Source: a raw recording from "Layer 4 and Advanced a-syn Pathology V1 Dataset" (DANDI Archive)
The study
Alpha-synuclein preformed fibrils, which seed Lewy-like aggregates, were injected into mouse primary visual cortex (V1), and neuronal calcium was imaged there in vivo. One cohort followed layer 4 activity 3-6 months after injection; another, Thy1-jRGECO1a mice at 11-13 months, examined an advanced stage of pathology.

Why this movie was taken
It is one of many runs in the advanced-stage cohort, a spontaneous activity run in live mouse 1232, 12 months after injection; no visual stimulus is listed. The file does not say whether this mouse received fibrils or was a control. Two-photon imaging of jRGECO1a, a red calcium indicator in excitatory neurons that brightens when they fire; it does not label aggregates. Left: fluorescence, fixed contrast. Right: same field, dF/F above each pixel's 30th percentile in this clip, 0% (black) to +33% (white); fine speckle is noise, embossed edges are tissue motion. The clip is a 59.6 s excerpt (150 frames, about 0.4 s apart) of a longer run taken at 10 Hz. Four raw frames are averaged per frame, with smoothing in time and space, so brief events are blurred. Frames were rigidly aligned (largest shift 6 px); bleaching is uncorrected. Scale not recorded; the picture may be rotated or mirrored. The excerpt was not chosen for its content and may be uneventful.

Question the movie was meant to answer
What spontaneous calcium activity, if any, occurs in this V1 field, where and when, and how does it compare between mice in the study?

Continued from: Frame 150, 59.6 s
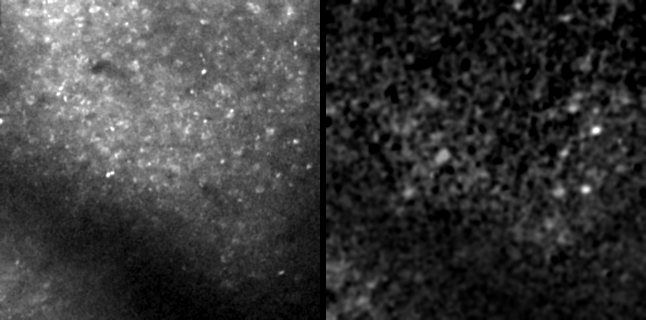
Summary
In this V1 field, spikes open voltage-gated calcium channels in excitatory neurons; jRGECO1a brightens as calcium enters and dims as it is cleared. With no listed stimulus, the cells fired sparsely and in staggered turns throughout. A cell farther right fired most often (about 12 bursts, including 8.0, 11.6, 24.4, 26.0, 30.0, 37.6 and 52.4 s). The soma beside the small dark spot fired about nine times and for longest, notably at 7.6-9.2, 14.4-16.4 and 20.4-22.4 s. A small source by the vessel shadow's border recurred about as often, and five times together with a distant partner. Other cells took part briefly: mid-field neighbours at 11.2 s and an adjacent pair at 29.2 s. Neuropil rose more widely near 2.8, 7.6, 11.2, 18.8 and 45.2 s, and quiets came near 13, 17.6, 41.6, 47.6 and 54.8 s. Most swings of up to about 13% left the isolated puncta unchanged, so shared synaptic drive is their likeliest cause; focus shifts contributed near 8.0 and 38.4-39.6 s.

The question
Partly. Spontaneous activity occurs at two levels. Single cells give brief transients, mostly outside the vessel shadow but also across it (29.6 s). The neuropil rises and falls over much of the field every several seconds; tissue in the shadow takes part in proportion, so its darkness hides single cells better than it hides these swings. The 11.2 s rise and the 13, 17.6 and 41.6 s quiets are the best supported, because changed illumination or blood absorption would have moved the puncta too. Small focus shifts are harder to exclude. Between mice, one-minute excerpts do not decide: the shared fluctuation had a standard deviation of about 2.5% here, 6.2% in another run of this same mouse in a different field, and 4.3-6.0% in three other mice. Differences within one mouse are thus as large as between mice, treatment is unknown, and no aggregates are labelled.

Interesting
First, a few cells fire repeatedly while most appear briefly. Fibril-injected mice showed raised spontaneous firing in awake somatosensory cortex [PMC8643497], but skewed firing is also normal in cortex. I am fairly sure these cells recur, but not that they are abnormal. Track cells over the full run and across days, in fibril and control mice, then stain for phosphorylated synuclein.

Second, activity is organised in small groups. Two distant border sources coincide at 4.8, 25.2, 34.0, 48.8 and 53.6 s, and the soma beside the dark spot often fires with a source below it. Both pairings exceed chance alignment; shared input is likely, a direct connection possible. The puncta-rich patch holds at least two cells that fire at different times (lower: 2.8, 4.8, 19.2, 37.2 s; upper: 8.8, 26.4, 47.6 s), so carrying such puncta does not silence a neuron. Test with the full run, faster frames and lysosomal staining.

Third, some neuropil changes sweep between upper tissue and tissue across the shadow over one to two seconds (4.4-5.6, 36.0-38.0, 48.8-50.4 s), in either direction. Travelling activity is possible; slow tilt or vessel changes could mimic it, so confidence is low. Test with a wider field, a calcium-independent reference channel, and records of vessel diameter, locomotion and respiration.

